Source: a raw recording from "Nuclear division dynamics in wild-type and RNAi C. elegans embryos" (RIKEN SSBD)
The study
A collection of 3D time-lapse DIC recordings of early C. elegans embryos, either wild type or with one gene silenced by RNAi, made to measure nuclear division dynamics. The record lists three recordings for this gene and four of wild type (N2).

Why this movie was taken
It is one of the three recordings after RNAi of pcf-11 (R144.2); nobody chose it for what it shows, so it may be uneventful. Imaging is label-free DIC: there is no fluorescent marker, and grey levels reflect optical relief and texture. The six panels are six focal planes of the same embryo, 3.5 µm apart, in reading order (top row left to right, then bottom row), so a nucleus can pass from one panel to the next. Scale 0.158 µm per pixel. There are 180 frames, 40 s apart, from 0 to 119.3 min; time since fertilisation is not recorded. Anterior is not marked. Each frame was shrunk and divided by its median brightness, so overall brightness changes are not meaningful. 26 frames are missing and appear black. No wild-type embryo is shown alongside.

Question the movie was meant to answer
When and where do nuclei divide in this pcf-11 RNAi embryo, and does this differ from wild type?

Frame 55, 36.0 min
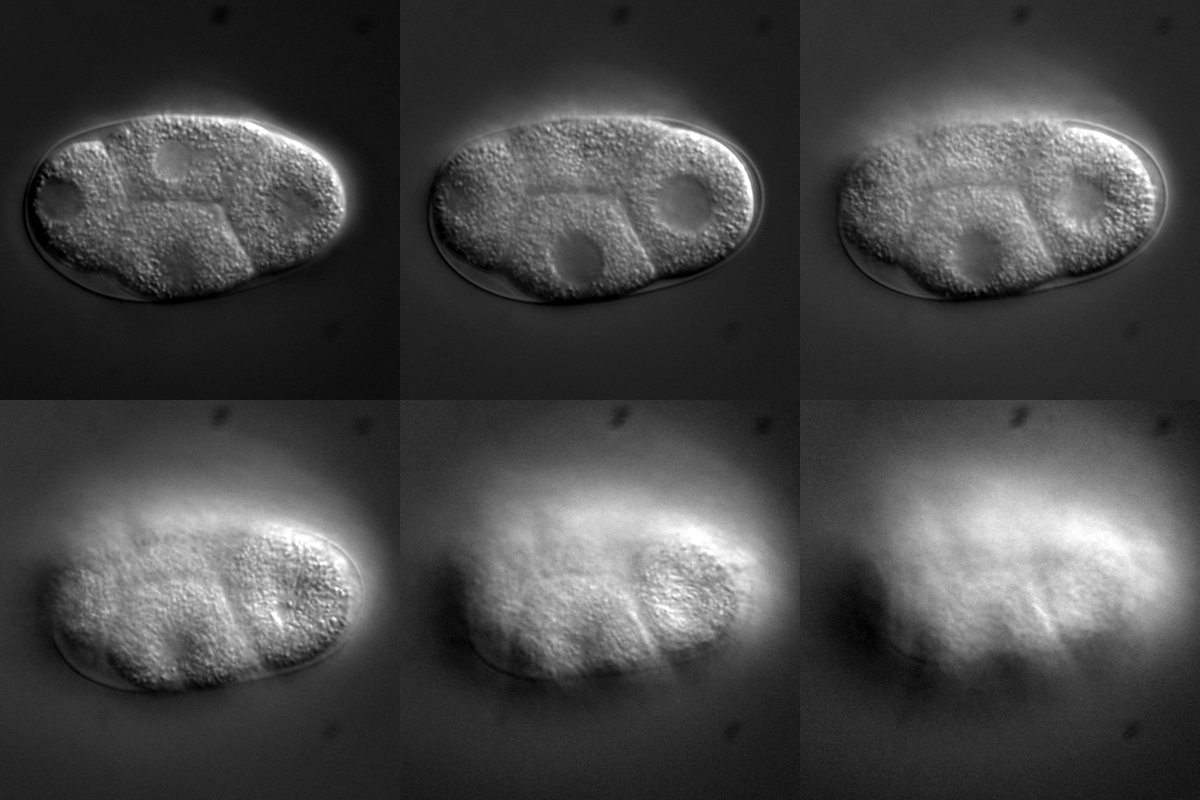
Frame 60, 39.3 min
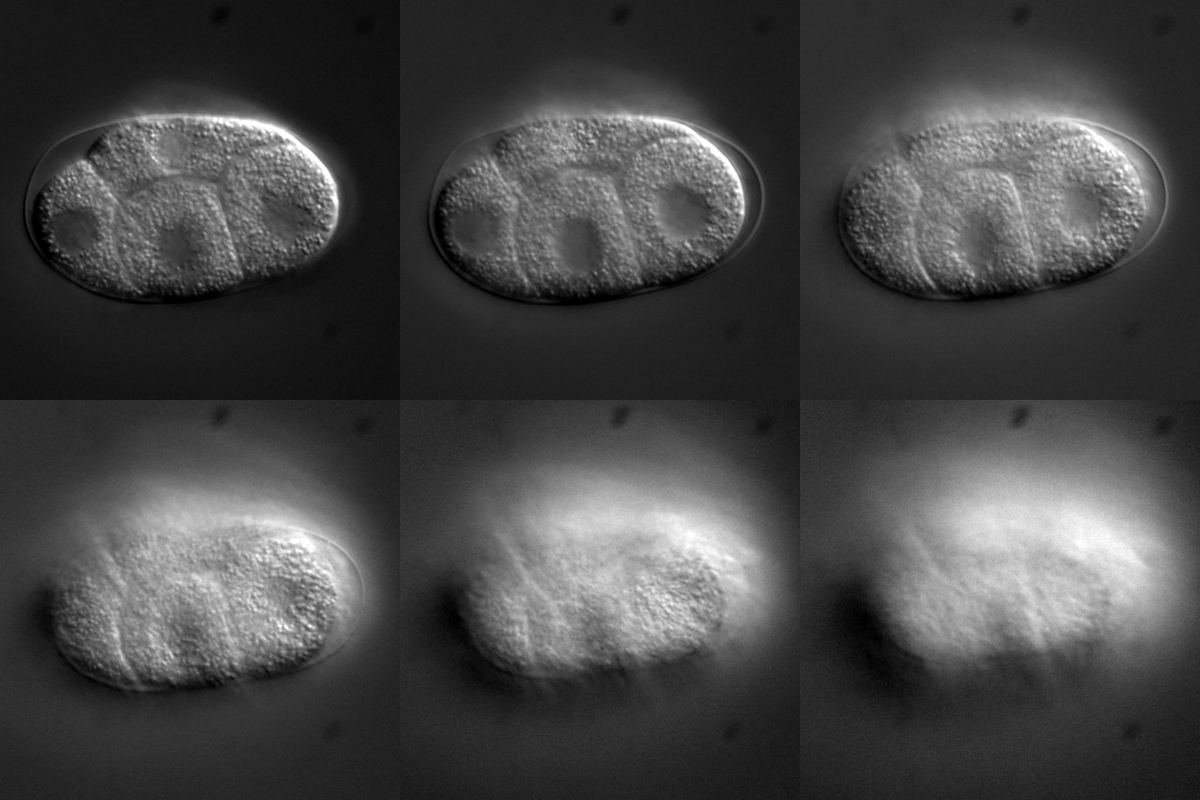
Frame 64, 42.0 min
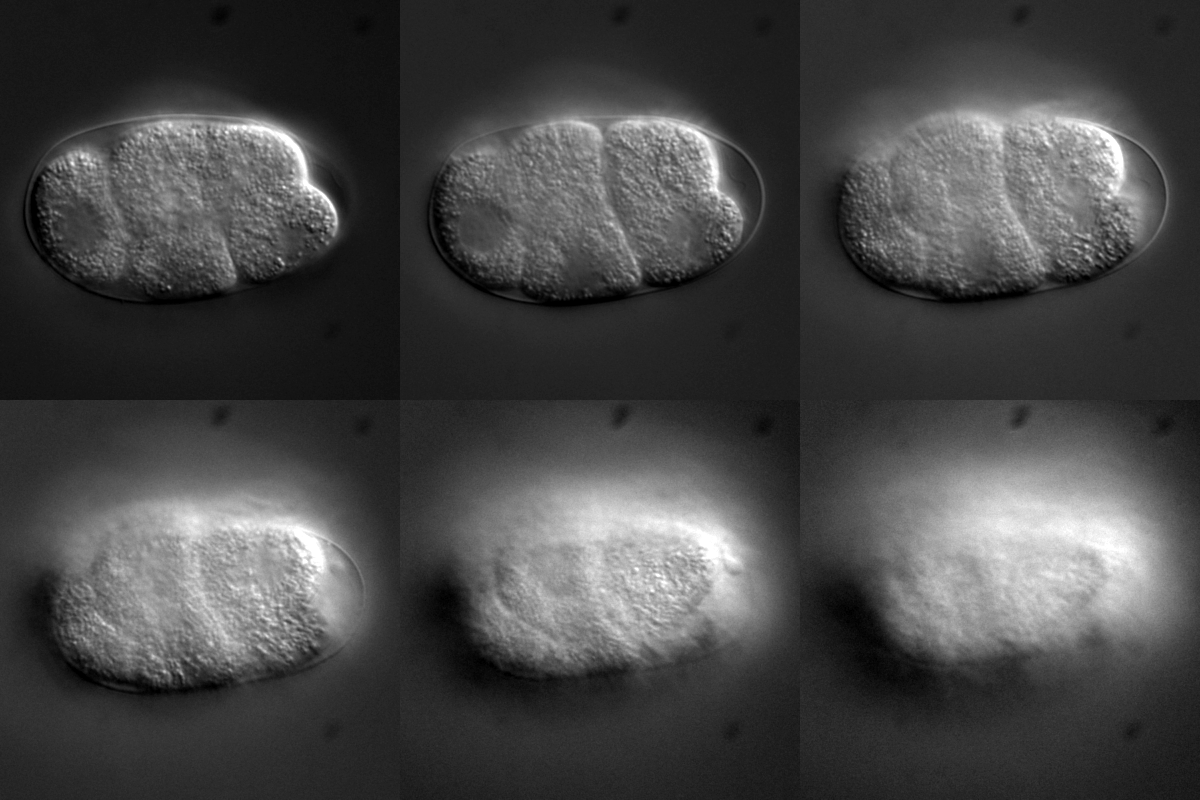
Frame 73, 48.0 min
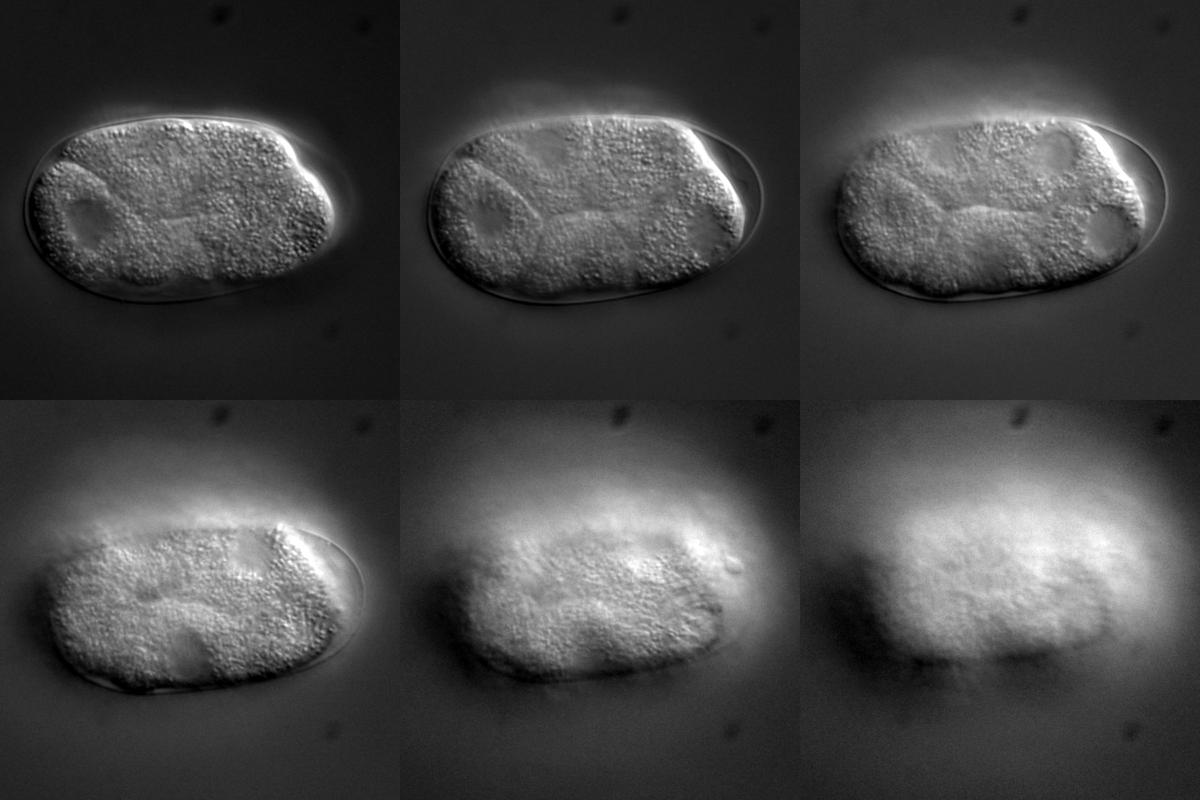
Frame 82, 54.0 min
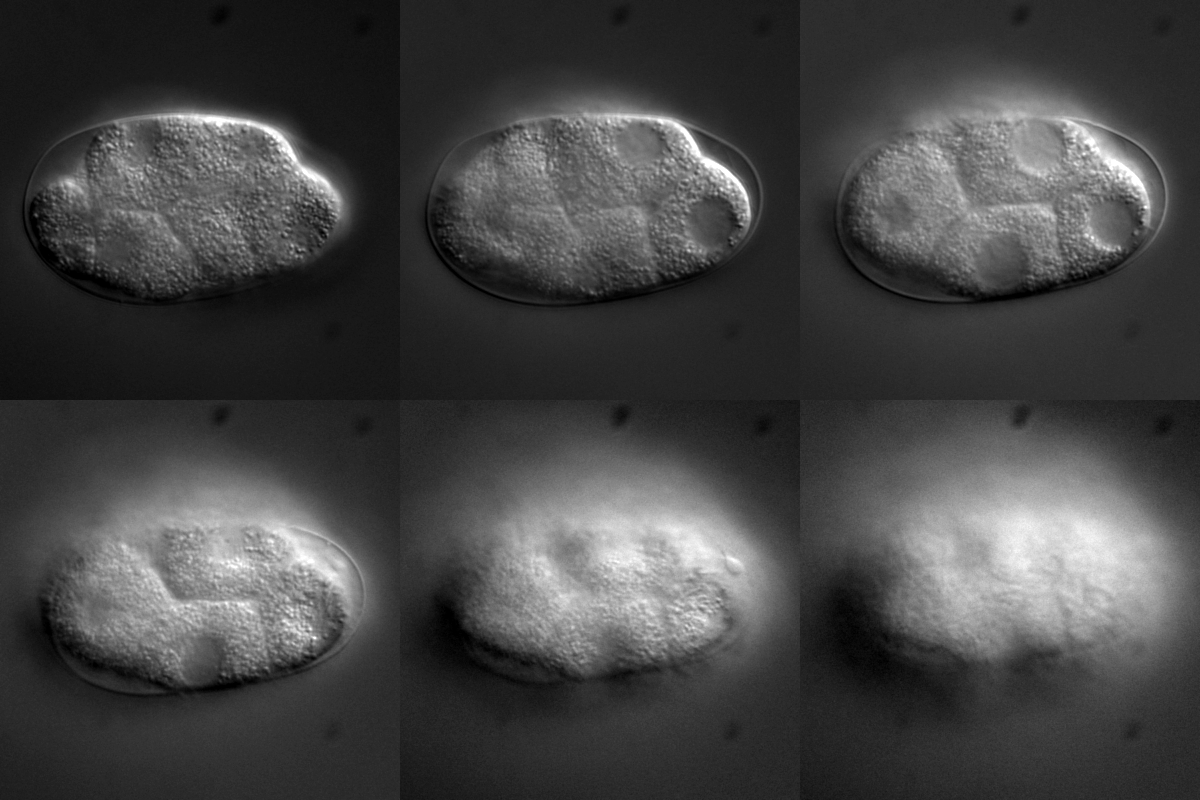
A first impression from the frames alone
The ventral side ends up on the opposite flank: a net roll of nearly 180°, not only the quarter turn in the notes. At 36-41 min EMS lies on the flank opposite ABp. From 54 min the likely E cell, and at 101-107 min the ingression gap under Ea and Ep, lie on the other flank, where ABp used to be. The notes call both flanks ventral without saying so. If the lineage calls are right, EMS was carried toward the viewer at about 41 min and its daughters carried on to the far flank by about 54 min. The view would then change from the embryo's left side to its right. Wild-type embryos under a coverslip are known to turn while AB daughters divide. A nearly half turn in two steps is an inference, and it matters because nuclear positions cannot be compared with wild type until the roll is removed. The alternative is that E was misidentified, although its long cycle and later ingression argue against this.

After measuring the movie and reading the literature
Worm embryo rolls over while its cells divide
In one worm embryo, between the 4-cell stage and about 25 minutes later, the belly side moved from one edge of the image to or toward the opposite edge, a roll of at least a quarter turn and possibly a half turn that was not seen in the one wild-type embryo that could be followed as far.

First, the gaps. No rigid fit was possible, because EMS and MS leave the stack. The late E flank could be assigned in 2 of 6 movies. Automatic AB angles do not show a second quarter turn. The fall in frame-to-frame correlation at AB division occurs in other movies too, so it is no evidence of rolling.

What is seen: at the four-cell stage anterior is right, EMS is on the upper edge and ABp on the lower. ABp-to-EMS points about 13° from image-up in 3 of 3 frames. As the AB cells enter anaphase (41-42 min) both come to lie top-to-bottom across the image, and the EMS nucleus, steady in the nearest plane to frame 62, is lost. P2 stays traceable. I infer a turn of about 75-90° that brought ventral toward the viewer and EMS above the first plane. No frames are missing from 58 to 80.

From about 52 min a wedge-shaped cell appears beside P3. All four AB nuclei are visible elsewhere and P2 has just given P3 and C, so it is probably E. It divides along the long axis at 67-69 min, and two large cells then lie near a lower-edge cleft at 102-110 min. The change of flank is therefore well supported.

Its size is not settled. C-to-E runs from 113-131° at 53-59 min to 149° at 65-66 min, which gives 100-136° net if both vectors track the same axis. In wild type 070111_02 the same change of vector runs backwards by 40-80°. If that embryo was still, the main roll is near 180°; if it tilted back, 110-135° stands. The first reader's near-180° is therefore possible but unproven, and part of the later change is probably cell rearrangement.

Comparison: no flank swap in the one other movie followed that far. At AB division EMS kept its flank in 4 of 5 other movies, including both other pcf-11 embryos; one wild type may have turned away from the viewer and one pcf-11 embryo may have tilted. Nothing here ties the roll to pcf-11.

The cause is untested. AB cells lengthening left-right in a mounted embryo is the likeliest. The nearest opened paper, PMC8794267, already mentions global rotation at the eight-cell stage of compressed embryos; the record is silent. What remains is one well-dated example and a practical warning: correct for view side before comparing nuclear positions. That two embryos starting on opposite sides reached one view is a lead only.

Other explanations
(1) Wedge cell is not E. Against: 4 of 4 AB nuclei and both P2 daughters are accounted for in the same frames, it touches P3, and it divides along AP after a long cycle. MS instead of E is the main alternative; its birth was out of the stack. About 10%. (2) Later change is cell rearrangement, not rigid roll. For: automatic AB angles hardly change from frame 69 to 82 while C->E is already 113-131°. Against for the first step: both AB cells and EMS shift together in two frames. Likely part of the later change, about 60%. (3) Focus shift or stage movement. Against: P2 nucleus and eggshell outline stay. About 3%. (4) pcf-11 phenotype. Against: 2 of 2 other pcf-11 embryos keep EMS on its flank through AB division. Their later course and a matched wild-type count are missing, so about 5%. (5) EMS nucleus lost at frame 63 by nuclear breakdown only. Against: in wt 070111_02 it stays visible about 5 frames after AB anaphase, one comparison; it does not explain AB cells lying across the image. About 5%.

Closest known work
Nearest opened: PMC8794267 (passages), compressed C. elegans embryos, whose 8-cell simulation includes 'long-range migration of ABpl as well as the global rotation of embryo'. Same: global rotation at this stage. Differs: a simulation; no flank swap or near half-turn in what I read. What is left as new: only this one recorded example and its size. PMC7394549 (opened): AB skew of about 20°, agarose-pad compression, whole-embryo rotations at first division (citing Schonegg 2014); differs in stage and size. PMC4269833 (opened): in passages returned, chiral rotations in four-cell embryos linked to left-right. PMC5769634 (opened): eggshell shape and 4-cell arrangement, no roll in passages returned. PMC11457935 (opened): no match for rotation. PMC6803361 (abstract only): rotational cortical flow under compression. That mounted embryos turn as AB daughters divide is established knowledge, not verified in a paper here.

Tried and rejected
Frame-to-frame correlation as a sign of roll: rejected, it drops at AB division in the other movies too. Texture-weighted depth centroid rejected (out-of-focus planes contaminate it); plane of minimum texture used. Automatic ABpr depth at frame 85 (z5) was a wrong fix and P3's depth centroid was contaminated, so both were discarded; ABa at frames 78 and 85 (0°) shows the noise. Main EMS 'track' after frame 63 rejected (texture 0.16-0.46 versus 0.03-0.10 before). EMS tracks in pcf-11 070424_01 and wt 030228_03 weaken after AB division and were not used for late position. Picture sheets in checks were not shown (limit reached), so late flanks in four movies and the cleft's depth were not measured. Could processing have produced it? Median division and shrinking do not move cells; frames 58-80 are all present (blank frames nearby are 57 and 81), so the turn is not a splice or gap. The six-plane excerpt does hide EMS above plane 1, limits angles, and leaves z-order unproven.

